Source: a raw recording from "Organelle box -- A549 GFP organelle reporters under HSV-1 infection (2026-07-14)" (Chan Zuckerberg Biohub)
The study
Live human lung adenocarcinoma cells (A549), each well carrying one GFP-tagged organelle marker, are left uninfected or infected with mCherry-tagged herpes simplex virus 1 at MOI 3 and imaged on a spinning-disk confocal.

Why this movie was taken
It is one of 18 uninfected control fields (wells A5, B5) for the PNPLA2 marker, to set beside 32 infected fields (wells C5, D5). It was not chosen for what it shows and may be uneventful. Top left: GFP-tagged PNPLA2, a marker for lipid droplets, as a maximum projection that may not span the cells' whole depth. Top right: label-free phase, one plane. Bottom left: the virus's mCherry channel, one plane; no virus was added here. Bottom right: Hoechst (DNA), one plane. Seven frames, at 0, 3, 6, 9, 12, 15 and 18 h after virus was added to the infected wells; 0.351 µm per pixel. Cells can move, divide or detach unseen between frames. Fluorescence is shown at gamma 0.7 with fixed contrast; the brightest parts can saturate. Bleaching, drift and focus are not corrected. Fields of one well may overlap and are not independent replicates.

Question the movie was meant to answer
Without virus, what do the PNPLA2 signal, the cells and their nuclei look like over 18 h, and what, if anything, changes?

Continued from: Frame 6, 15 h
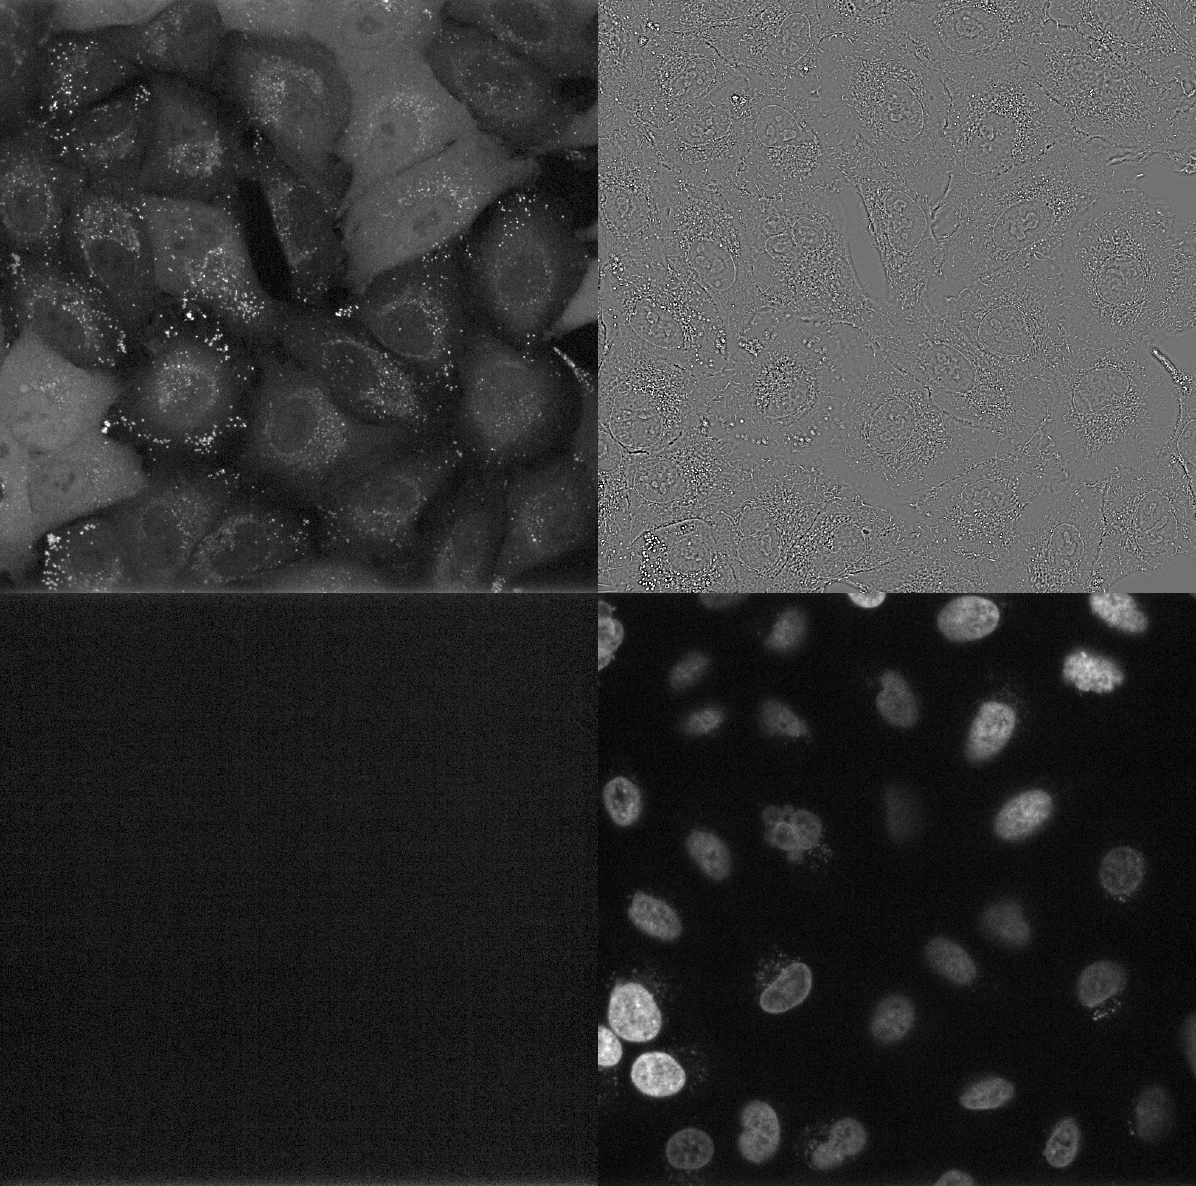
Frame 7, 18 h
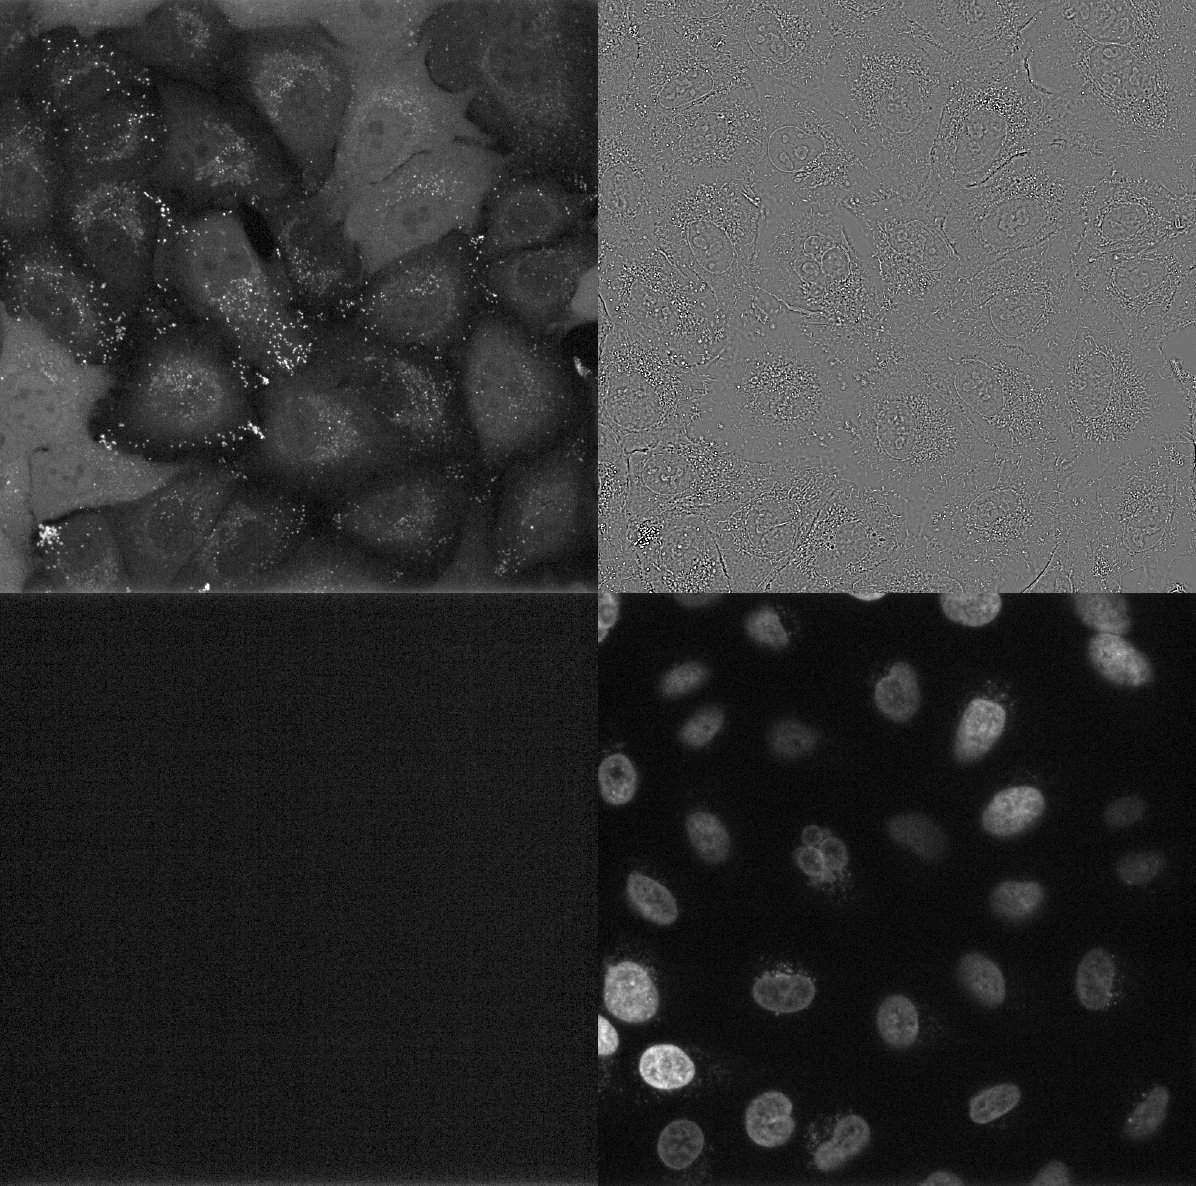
The uninfected layer is still proliferating as it nears confluence. At the right, one large cell has been replaced by two smaller ones with small, dim nuclei, and PNPLA2 puncta lie in both, so it has probably divided and its daughters have already re-spread. The upper-right daughters' lumpy nuclei have become smooth ovals, which supports early G1 chromatin decondensation. They now touch, with no clear cell boundary between them, so cell overlap or regressed cytokinesis is possible.

In the lower-left cell, the PNPLA2 ring has opened: a beaded row and clumps still mark the lower margin, farther from the nucleus, and the phase granules there have thinned. Cell spreading, droplet transport or breakdown could each explain this. Its nucleus has turned and rounded somewhat but keeps a flattened face beside its Hoechst puncta. The wedge cell gathers puncta toward one end, keeps its multilobed nucleus and is closing the slit.

Over 18 h, division, migration and cell-by-cell PNPLA2 rearrangement thus occur without virus. They run alongside a population-wide shift: PNPLA2 signal in puncta has fallen by about 60% since 0 h while total signal in the field has barely changed, so the lipase has probably become less droplet-concentrated as cells spread and multiply.

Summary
A549 cells store fatty acids as triglyceride in lipid droplets, and PNPLA2 starts releasing them. The tagged lipase appears as puncta, probably on droplets, over a diffuse pool that varies between cells. At 0 h the cells form a loose layer with a late mitosis and a probable dead cell. By 6 h they have spread into the gaps, and a wedge-shaped cell with a multilobed nucleus, probably arriving from outside the field, is evident. New small-cell pairs indicate divisions by 9 h, another cell is in mitosis at 12 h, and further pairs appear at 15 and 18 h. Most divisions are inferred because the 3 h gaps hide cytokinesis. Puncta persist in the mitotic cells and in the probable daughters, and elsewhere shift between perinuclear clusters and cell margins. Meanwhile the puncta fade across the population, most steeply in the first 3 h. By 18 h spreading and proliferation have nearly closed the layer.

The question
The movie answers much of it. Without virus, most cells stay viable, migrate, divide and grow from about two-thirds coverage to near confluence. Most nuclei remain smooth ovals, but lobed nuclei occur throughout, and Hoechst puncta lie beside several. PNPLA2 does change: the signal in puncta falls by about 60% from 0 to 18 h, pausing between 9 and 12 h, while total signal in the field stays within about 5%. Diffuse signal per cell area falls less, by about 30%, as cells spread. Three other uninfected fields, from both control wells, lose 55–64% of their punctate signal, so this drift belongs to the baseline and must be allowed for before blaming HSV-1. The steady total argues against bleaching of the whole pool as the only cause. Droplet consumption, lipase release from droplets, cell thinning or focus could contribute. Lung cancer cells, A549 included, draw on droplets for growth and survival in starvation (PMC9604479), so consumption is plausible, but nothing here measures lipid.

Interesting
1. The wedge cell keeps a multilobed nucleus from 6 to 18 h while migrating, so the cell tolerates this shape. It probably entered the field with it; missegregation or failed mitosis could have produced it. I am confident of its persistence, not its origin. Frequent imaging with histone and lamin reporters would test this.

2. One lower-left cell's PNPLA2 puncta go from marginal clumps (6, 9 h) to an arc (12 h), a near-complete ring (15 h) and a sparser beaded margin (18 h). In other cells, nutrient starvation disperses droplets to the periphery along detyrosinated microtubules (PMC4446796). The same may happen here, or the lipase may load and leave droplets. The rearrangement is clear; its mechanism is not. A neutral-lipid dye, rapid imaging and microtubule disruption or PNPLA2 inhibition could separate these.

3. Hoechst puncta sit beside nuclei that flatten, and in that same cell the flattened face persists from 9 to 18 h as the nucleus turns. They could be dye-loaded lysosomes or mitochondrial DNA, with crowded organelles indenting the nucleus. The association is moderately sure, the cause speculative. Lysosome and mitochondrial markers, plus organelle dispersal, would test it.

